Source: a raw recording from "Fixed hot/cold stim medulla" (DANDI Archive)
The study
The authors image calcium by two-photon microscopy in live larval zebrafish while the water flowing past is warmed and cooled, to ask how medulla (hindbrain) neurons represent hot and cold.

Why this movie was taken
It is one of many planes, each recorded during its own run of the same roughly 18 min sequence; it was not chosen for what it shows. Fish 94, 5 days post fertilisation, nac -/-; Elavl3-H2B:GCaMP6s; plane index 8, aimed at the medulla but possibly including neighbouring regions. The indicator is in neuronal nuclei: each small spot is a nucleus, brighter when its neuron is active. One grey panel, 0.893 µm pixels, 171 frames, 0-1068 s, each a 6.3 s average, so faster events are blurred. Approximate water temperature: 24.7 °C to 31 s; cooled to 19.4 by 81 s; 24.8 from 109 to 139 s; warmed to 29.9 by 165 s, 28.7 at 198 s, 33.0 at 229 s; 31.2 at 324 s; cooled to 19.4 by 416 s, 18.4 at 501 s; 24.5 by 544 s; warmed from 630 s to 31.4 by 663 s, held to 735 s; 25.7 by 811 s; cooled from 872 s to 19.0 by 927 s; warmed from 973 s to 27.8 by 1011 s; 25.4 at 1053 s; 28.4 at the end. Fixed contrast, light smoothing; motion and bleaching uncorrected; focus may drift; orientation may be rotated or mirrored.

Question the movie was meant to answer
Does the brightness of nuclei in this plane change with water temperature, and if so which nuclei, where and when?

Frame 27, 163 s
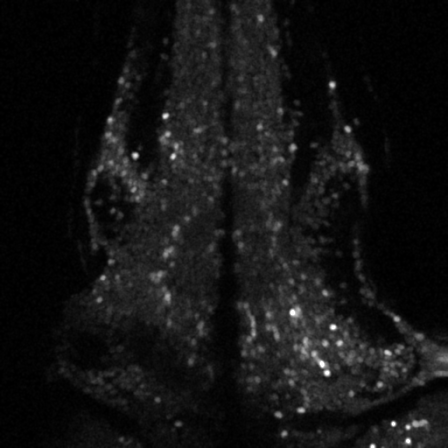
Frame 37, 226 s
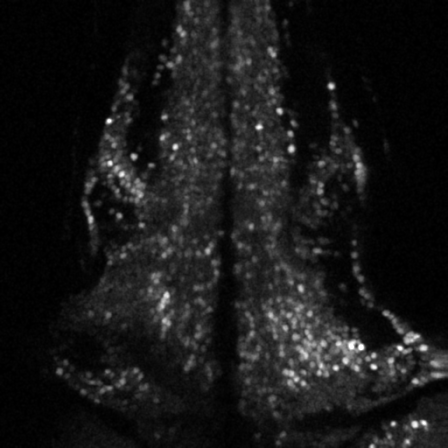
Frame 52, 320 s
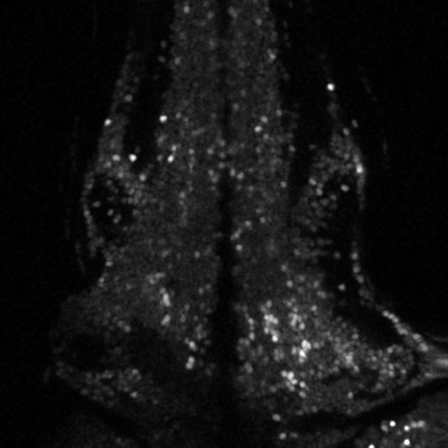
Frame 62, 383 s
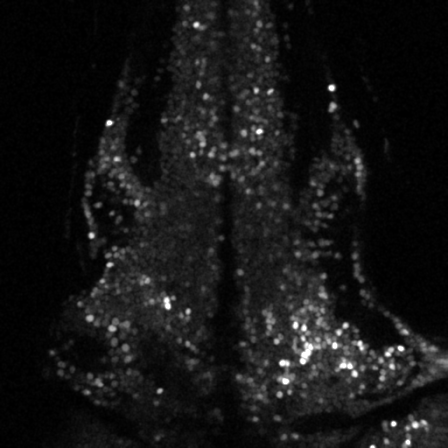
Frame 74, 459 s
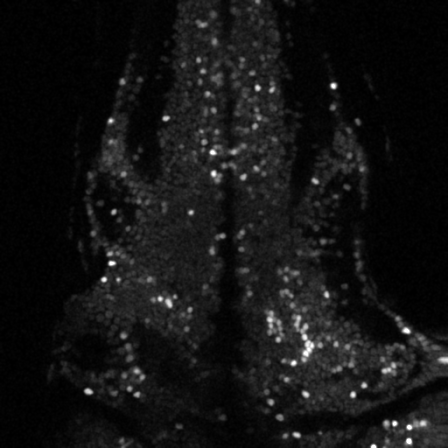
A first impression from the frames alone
A single neuron that lights up during the deep quiet of rewarming and is bright after several warmings. Seen: at 547 s, when nearly the whole plane is at its dimmest, one nucleus beyond the end of the chain is among the brightest cells. A bright nucleus at about this place is visible at 163-182 s, 547-647 s, 1037 s and more weakly at 1068 s, and is inconspicuous in the cold views at 50-88, 383-515 and 898-980 s. The notes describe two bright rostral neurons only at 1030-1062 s and do not link them to the earlier episodes. Inference: it could be a warming-driven neuron, or an inhibitory neuron whose firing accompanies the suppression around it. Weakness: at 1005 s, in a layer resembling 547 s and also during rewarming, it is not conspicuous, and several other episodes fall in warm-displaced layers.

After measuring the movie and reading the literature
One nerve cell lights up as cold water rewarms
In one fish larva's brain, a single nerve cell that stayed dim in the cold switched on, in focus, during two of three rewarmings from cold water, while most cells around it were fading; why it fires is not known.

Two things first. No tail movement was recorded, so a swimming or arousal neuron cannot be separated from a thermal one. And the count is small: one nucleus, on in two of three rewarmings from cold.

What is seen is solid. The nucleus at (323,366), just beyond the end of the chain, rose from 0.15 of display range at 514 s to 0.52 at 534 s (23 °C) and the ceiling at 541 s (24 °C), and stayed bright for most of 100 s. The plane moves with temperature in this recording, so focus was the main worry. During the rise the surround, with the cell masked, keeps a correlation of 0.82-0.88 with the 547 s view; the nucleus is already visible and dim in focus; and its width does not change. It gained 0.85 where the next of 578 nuclei gained 0.18. Averaging 15 raw frames blurs timing and smears motion but would not lift one nucleus alone. Clipping hides the peak. In later warm episodes axial movement could mix this nucleus with one beside it.

The first reader missed the third rewarming. The cell fired at 987-993 s (20.8-22.6 °C), the top riser of 599 nuclei, in a test not used to pick it. In the first rewarming, after a brief cold, it barely changed (0.19 to 0.26).

Temperature alone does not set it. In similar layers at 24-26 °C it averaged 0.32 early, 0.97 after cold and 0.16 after heat. Other measurements speak against a plain warming response: it went dark at 999-1012 s while the water still warmed, was bright at 1029-1053 s while it cooled, and blipped at 791-797 s during cooling.

That it silences its neighbours is not supported. In the second rewarming the chain lost half its brightness before the cell rose, and came back while it stayed bright (rho=-0.12). In the third, the chain's dip and the cell's rise share a frame, so timing there does not help, and transmitter type is unknown.

The cell was matched in none of five other movies. Nuclei picked on the second rewarming rose again in the third in three of five, later than this one; one failed and one had unusable layers. Fish 92 gives the closest likeness.

A history-dependent, rewarming-recruited neuron is the best reading (about 50%), with a motor or arousal neuron close behind (about 38%). The nearest paper opened, PMC8456632, covers temperature and swimming without imaging. Likelier thermosensory papers could not be opened. It is a real event and probably a new case of a known kind.

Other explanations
1. Swimming, arousal or state-related neuron, possibly itself triggered by temperature change: about 38%. For: variable duration, missed first rewarming, early shut-off at 999 s, firing during cooling, dip at 565-571 s. Against: silent in both long colds; top riser at both late ramps. No tail recording, so not excluded.
2. Inhibitory neuron causing the surrounding quiet: about 3%. Against: the chain falls from 0.74 (496 s) to 0.36 (521 s) while this cell is at 0.15-0.18; the cell is at 0.98 when the chain is back at 0.94-0.95 (590-596 s); rho=-0.12, p=0.29, 75 matched frames. Limits: both signals are slow and the frames 6.3 s. In the third rewarming the chain minimum (0.37) and the cell's rise fall in the same frame (987 s), which would fit this rival. Transmitter unknown.
3. Focus or drift artefact: under 3% for 521-552 s and about 5% for 987-993 s; about 30% for parts of the later warm episodes.
4. Absolute warm thermometer: about 4%. Against: different brightness at the same temperature and similar layer.
5. Different cells in different episodes: unlikely for 521-640 s and 987-993 s, possible for 163-260 s and 646-750 s.

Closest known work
Nearest opened: PMC8456632 (passages read), larval zebrafish swimming at different uniform temperatures; it says the thermotaxis circuits have been identified, citing Haesemeyer 2018. Same: larval zebrafish and temperature. Differs: behaviour, not neural imaging. Left as new relative to it: the time course of a single hindbrain nucleus across cold, rewarming and heat.
PMC13121368 (passages read): whole-brain activity mapping with acoustic stimuli; cites Palieri 2024 on the preoptic area in temperature navigation. Differs: no temperature stimulus in the passages read.
PMC10849091 (Palieri 2024): tried, not in the open collection. Haesemeyer 2018: title search did not find it, and a guessed id was not available. From memory it reports heat ON, OFF and adapting hindbrain types; a lead, not a test.
PMC10624821 (abstract only): Drosophila thermosensory ON transients that track temperature change. Similar coding, different animal.

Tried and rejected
A mirror-position nucleus at (135,370), also bright at 547 s, looked like a contralateral partner; its trace is on from about 427 s in the cold and off after 552 s, so the pair idea was dropped. An inverse relation with the chain was tested and not found. Whole-region layer clustering was replaced by local registration with the cell masked. In the other movies candidates were picked from the risers of the second rewarming; for fish 72 the traced (222,167) was the second-largest riser, not the top one (379,414), which was not traced. "Off after heat" at 860-872 s holds in all 4 non-excluded movies numerically, but the plotted layer match then looks poor for fish 94 plane 5 and fish 72, so I rely on it only for fish 92. Fish 94 plane 13 (median correlation 0.49) was not counted. An earlier version of this report counted 4 of 5 movies; fish 94 plane 5 fails the third rewarming, so this is now 3 of 5.

